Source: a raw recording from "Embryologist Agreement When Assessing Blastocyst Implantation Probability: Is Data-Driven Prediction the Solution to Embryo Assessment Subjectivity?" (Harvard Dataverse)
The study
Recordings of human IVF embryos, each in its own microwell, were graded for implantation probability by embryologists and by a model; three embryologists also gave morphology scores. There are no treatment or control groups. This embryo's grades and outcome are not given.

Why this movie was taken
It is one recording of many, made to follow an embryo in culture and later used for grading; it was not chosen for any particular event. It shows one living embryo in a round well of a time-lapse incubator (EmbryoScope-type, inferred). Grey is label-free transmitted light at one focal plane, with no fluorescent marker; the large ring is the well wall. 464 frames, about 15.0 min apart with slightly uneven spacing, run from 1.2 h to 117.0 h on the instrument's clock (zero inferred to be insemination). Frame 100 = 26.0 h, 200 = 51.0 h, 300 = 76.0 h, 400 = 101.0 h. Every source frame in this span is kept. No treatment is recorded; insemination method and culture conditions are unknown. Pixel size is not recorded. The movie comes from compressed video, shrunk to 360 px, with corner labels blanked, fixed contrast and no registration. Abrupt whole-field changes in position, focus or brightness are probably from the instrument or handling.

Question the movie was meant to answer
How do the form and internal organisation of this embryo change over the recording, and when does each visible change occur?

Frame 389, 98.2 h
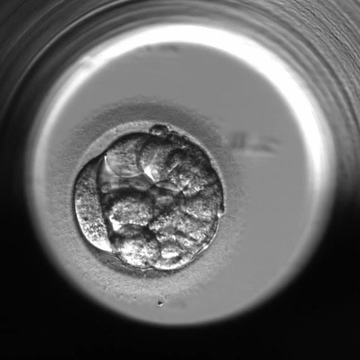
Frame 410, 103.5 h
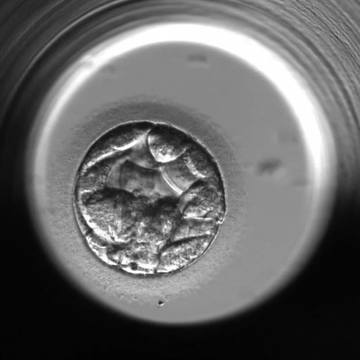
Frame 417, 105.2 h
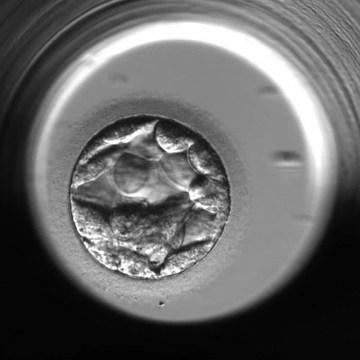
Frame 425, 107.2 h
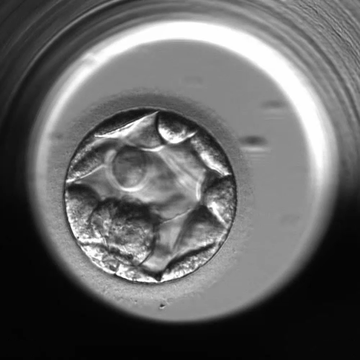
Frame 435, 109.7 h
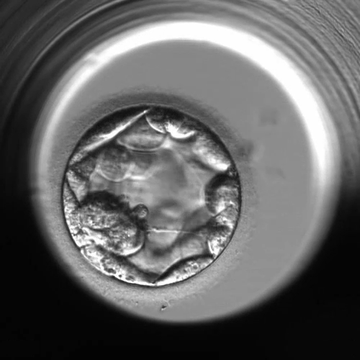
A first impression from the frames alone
The first cavity opens on the side that later holds the inner cell cluster, so the embryonic axis appears to be reset. Frames: at 97.0-98.2 h fluid parts the left cell from the inner cells. This cavity is gone by 100.7 h. By 103.5 h the new cavity lies centrally and above, over a lower cell bank, and from 107 h the candidate inner cell mass sits lower left, then left. A rounded body excluded at the lower left near 100 h is still there at 110.0 h, which argues weakly against gross rotation. Established: the cavity side normally defines the abembryonic pole. Inference: an early lumen need not fix the final axis, and losing it may let the axis be chosen again. The notes record both cavities but not the change of side.

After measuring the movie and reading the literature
Lost first cavity reopens; axis reset not shown
In this human embryo the first fluid space empties and a cavity reopens within about three hours, overlapping where the wider part of the first had been, and the movie does not show that the embryo's axis was reset.

The tests that an axis reset most needs, a focal stack and tracking of the cells beside the first fluid, cannot be run on this single-plane movie. The test I could add, overlap against chance, weakened my first reading as well as the reader's.

From about 96.5 h fluid opens as a thin slit along a large left cell and a wider wedge between the upper cells and a central inner cell. From about 99 h it empties and is unresolved at frames 397-401. It reappears under the upper cells at 402-404 and becomes the blastocyst cavity. Loss and return are seen.

The change of side is only partly there. The slit, 21-24% of the first fluid, lies 98-100% inside the final inner cell mass outline, which favours the reader. The wedge, the other 76-79%, lies 90-92% inside the later cavity and 3-4% inside the final inner cell mass. The centroid of the early lumen is about 45 degrees from the second, more than outlining jitter; its last remnant is about 14 degrees away, within jitter. Whole-outline overlap with the later cavity (79-85%) is matched by 18-19% of random turns, so it cannot prove that the same space refilled.

The inner cell mass moves mostly afterwards: 239 degrees at frame 412, 217 at 434, 193 at 464. Between 412 and 434 it withdraws from the right with its left edge nearly fixed. The slit's ground is therefore fully inner-cell-mass ground only late, without any need for a reset at 100 h. In-plane turning is a few degrees, by a method that recovers imposed turns, though it is weak around frames 394-398. Tilt is untested.

Three of the four embryos lose a first cavity: GTKY_919 refills on the same side, IHGN_482 about 80-130 degrees away, and this one in between. None shows an axis reset; IHGN_482's inner cell mass is not settled. SIXD_1192 shows no full loss.

Mouse studies describe transient pockets coalescing into one cavity, theory allows collapse and repositioning, and human collapse with re-expansion is documented. The dataset record does not mention the event and the paper was not found.

Could the data handling produce it? One focal plane could make an emptied or shifted cavity out of a change in depth; compression and shrinking limit thin slits. Nothing was averaged and every source frame was kept. All outlines are mine, unblinded. Cause and mechanism are untested.

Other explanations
1. Several connected pockets, with the left slit closing for good and the upper pocket refilling (normal coarsening). About 22%. For: slit and wedge behave differently (slit 0% and wedge 30-51% in the frame-404 lumen); multiluminal onset is known in mouse. Against: both vanish for about an hour. It also needs no axis reset.
2. Axis reset. About 8%. For: slit 98-100% inside the final ICM outline; about 45 deg lumen shift. Against: no axis was established at 98 h; the wedge, 76-79% of the fluid, is on the later cavity side; the ICM bank at 412 is about 92 deg from the early lumen and about 122 deg from its remnant; the ICM reaches the slit's position only later. The decisive tests (focal stack, lineage tracking of the slit's cells) cannot be run on this one-plane movie.
3. Tilt or rotation. About 7%. In-plane turn beyond a few degrees is disfavoured; tilt in depth is not testable.
4. Vacuole or focus artefact. About 3%. The space follows several cell borders, but depth is untested.

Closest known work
Nearest, PMC6912163 (opened by passages): mouse; microlumens appear throughout and coalesce over 2-3 h; cites several pockets at trophectoderm bases coalescing to form the abembryonic pole. Same: an early fluid site need not be the final cavity. Differs: mouse, 3D fluorescence; the retrieved passages do not describe loss and refilling.
PMC8445475 (opened by passages plus discussion): 1D theory; lumens coarsen, reverse, merge or collapse, and biased pumping can place the cavity. Differs: no human embryo.
PMC10546075 (opened by passages): human blastocyst spontaneous collapse, usually followed by re-expansion. Differs: during expansion; no cavity side or axis in the retrieved passages.
PMC6993169 and PMC3088645: abstracts only.
Left as new: only a comparison, in human embryos, of first-lumen side with final ICM side. I found none in print, and this movie does not settle it.

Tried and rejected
My own overlap argument (79-85% of the first lumen inside the second cavity) was tested against random turns and is weak; it no longer carries the conclusion. Speck-based drift tracking failed at the crop edge. The first low-texture script crashed; the repeat missed most of the early lumen. Tracking an upper cell edge slid along the boundary, x 157 to 199. Polar correlation at longer lags lost its match at several pairs, including 392-400. PMC4491087 could not be opened. Searches for a human first-lumen versus ICM-side study gave nothing.

